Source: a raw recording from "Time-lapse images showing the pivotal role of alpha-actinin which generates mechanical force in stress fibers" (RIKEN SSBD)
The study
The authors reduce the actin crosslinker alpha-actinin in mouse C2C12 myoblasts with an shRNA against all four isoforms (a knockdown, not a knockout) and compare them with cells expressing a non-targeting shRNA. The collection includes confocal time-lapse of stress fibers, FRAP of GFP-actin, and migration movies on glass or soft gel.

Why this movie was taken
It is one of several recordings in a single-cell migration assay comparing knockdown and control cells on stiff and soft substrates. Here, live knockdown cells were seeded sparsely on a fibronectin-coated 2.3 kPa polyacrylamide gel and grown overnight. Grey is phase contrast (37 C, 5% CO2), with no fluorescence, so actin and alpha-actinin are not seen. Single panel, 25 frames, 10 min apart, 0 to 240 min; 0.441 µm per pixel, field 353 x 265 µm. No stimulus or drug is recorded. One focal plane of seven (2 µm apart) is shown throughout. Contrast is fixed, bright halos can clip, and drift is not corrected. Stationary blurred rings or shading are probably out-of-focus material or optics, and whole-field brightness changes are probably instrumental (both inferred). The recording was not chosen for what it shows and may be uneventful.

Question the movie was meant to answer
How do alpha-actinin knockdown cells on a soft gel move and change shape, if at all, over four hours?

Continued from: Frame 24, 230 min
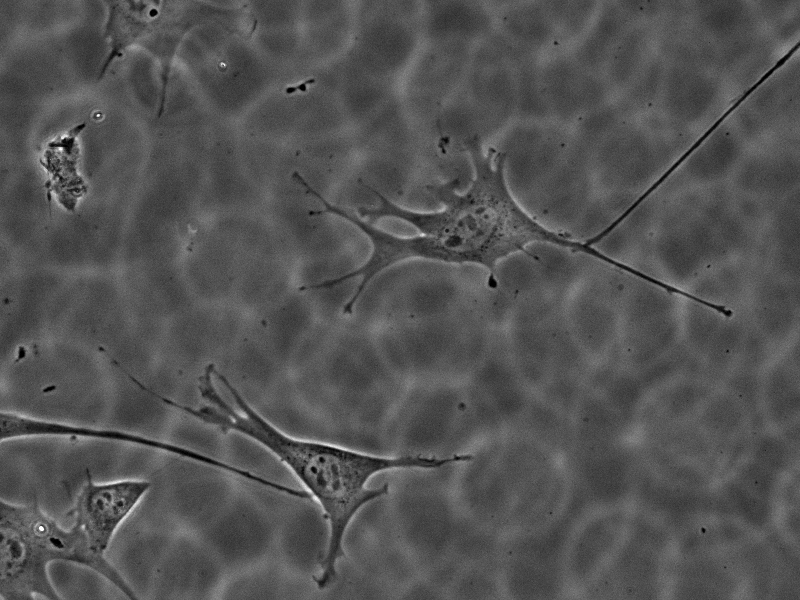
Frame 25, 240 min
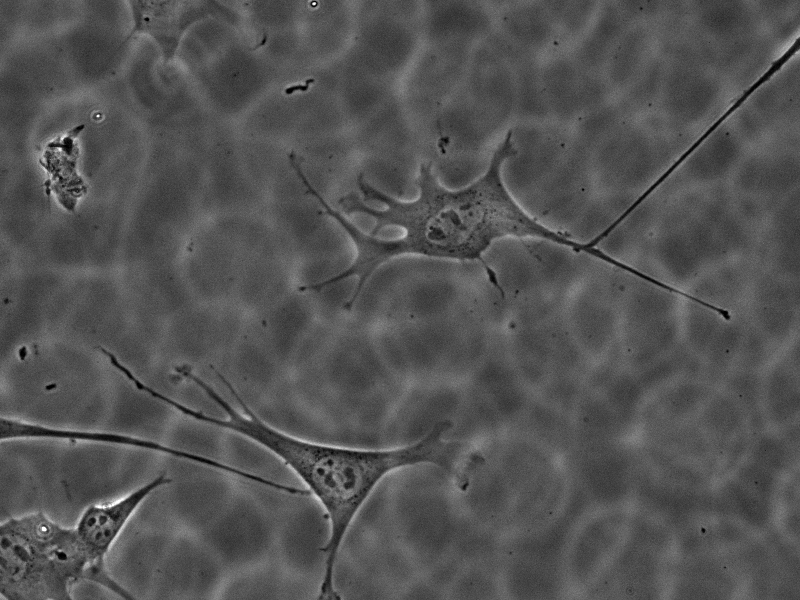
The multipolar cell loses the single front it was building: its upper lamella splits into two pointed arms joined by a concave, probably contractile edge. Its nucleus shifts about 8 µm sideways toward the branched arms, one of which lengthens, while the opposite anchors hold. I was therefore wrong that upward protrusion now outweighed them.

The flat neighbour becomes more polarised. Its webbed side narrows into thin, tail-like processes, while the opposite arm absorbs a side branch and ends in a ruffled lamella. Its nucleus follows that front by about 5 µm, although the other cell's process stays attached.

The teardrop sister's fast run is ending, but it does not reverse: its nucleus moves only about 11 µm, still toward the adjoining flat cell, as its free tip extends behind it. Contact with that cell probably slows it. The cell freed from the refractile material withdraws trailing arms as it leaves view.

Over four hours, these knockdown cells divide, respread, crawl and release tails, though often with competing fronts. Whether alpha-actinin loss changes their speed or persistence requires the control.

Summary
These knockdown myoblasts move when protrusion at one end outweighs adhesion at the others, and contraction then pulls the body forward. On the soft gel they still complete this cycle. The spindle cell extended from 30 min, freed its rear by 60 min and shortened behind a ruffled front at 70 min. Its nucleus lay roughly 75 µm from its start by 80-90 min, then drew back about 15 µm by 110 min.

Two rounded cells divided at 20-30 min. Their daughters began flattening at 40 min, compacted at 50 min, then respread unequally. One teardrop daughter later made the fastest run of any spread cell, about 50 µm from 210 to 230 min.

The multipolar cell kept building and losing arms. Each step was small, but its nucleus ended about 40 µm from its start, so my "no net travel" held only over short intervals. One long arm kept nearly the same anchor from 70 to 240 min. Myosin tension is inferred throughout.

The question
The movie answers the descriptive question partly. The knockdown cells move and reshape markedly, but intermittently and differently from cell to cell. Spindle-like cells crawl through stretch and tail release (0, 40, 60 and 70 min). Multipolar cells renew competing arms and shift slowly (0, 70, 170 and 240 min). Division and respreading add further shape change (20-110 min). One late tail release moved the edge-cluster cell little (170 min), so release alone does not ensure travel.

The movie cannot show whether alpha-actinin loss alters speed, persistence or shape. In two non-targeting control recordings on the same gel, one cell also stretches, frees tails and reverses, and another holds opposing arms while its nucleus shifts only about 25 µm in four hours. These modes are therefore not peculiar to knockdown, but so few cells allow no comparison of rates. Knockdown level is unknown in each cell, several cells leave view, and contact affects some paths.

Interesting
1. The teardrop cell kept an anchored tail through division. The daughter that flattened first probably inherited it, and it was freed only at 150-160 min. The tail may pass positional memory to one daughter, as retraction fibres do elsewhere (PMC7614879). However, the flat cell beneath also moved about 13 µm the same way at 20-30 min, so the pair may have been partly carried. I am fairly sure of the movement, less of the cause. Severing the tail by laser at rounding, or imaging integrins in many divisions, would test this.

2. The spindle cell's process met the multipolar cell by 120 min and stayed through 240 min, with over 100 µm still visible after its nucleus left view. It could be a cadherin contact, an early step toward fusion or simple entanglement. Persistence is clear, the meaning is not. Cadherin imaging and dye transfer would separate these.

3. Beads left by a retracting arm at 40 min, first spread over about 22 µm, drew together by 120-160 min into one fragment about 12 µm long, which then kept changing shape without clearly shortening further. Connecting membrane, fibronectin or residual actomyosin may recoil. I am moderately confident they are the same remnants. Membrane, actin and fibronectin labels, with blebbistatin, could identify the force.

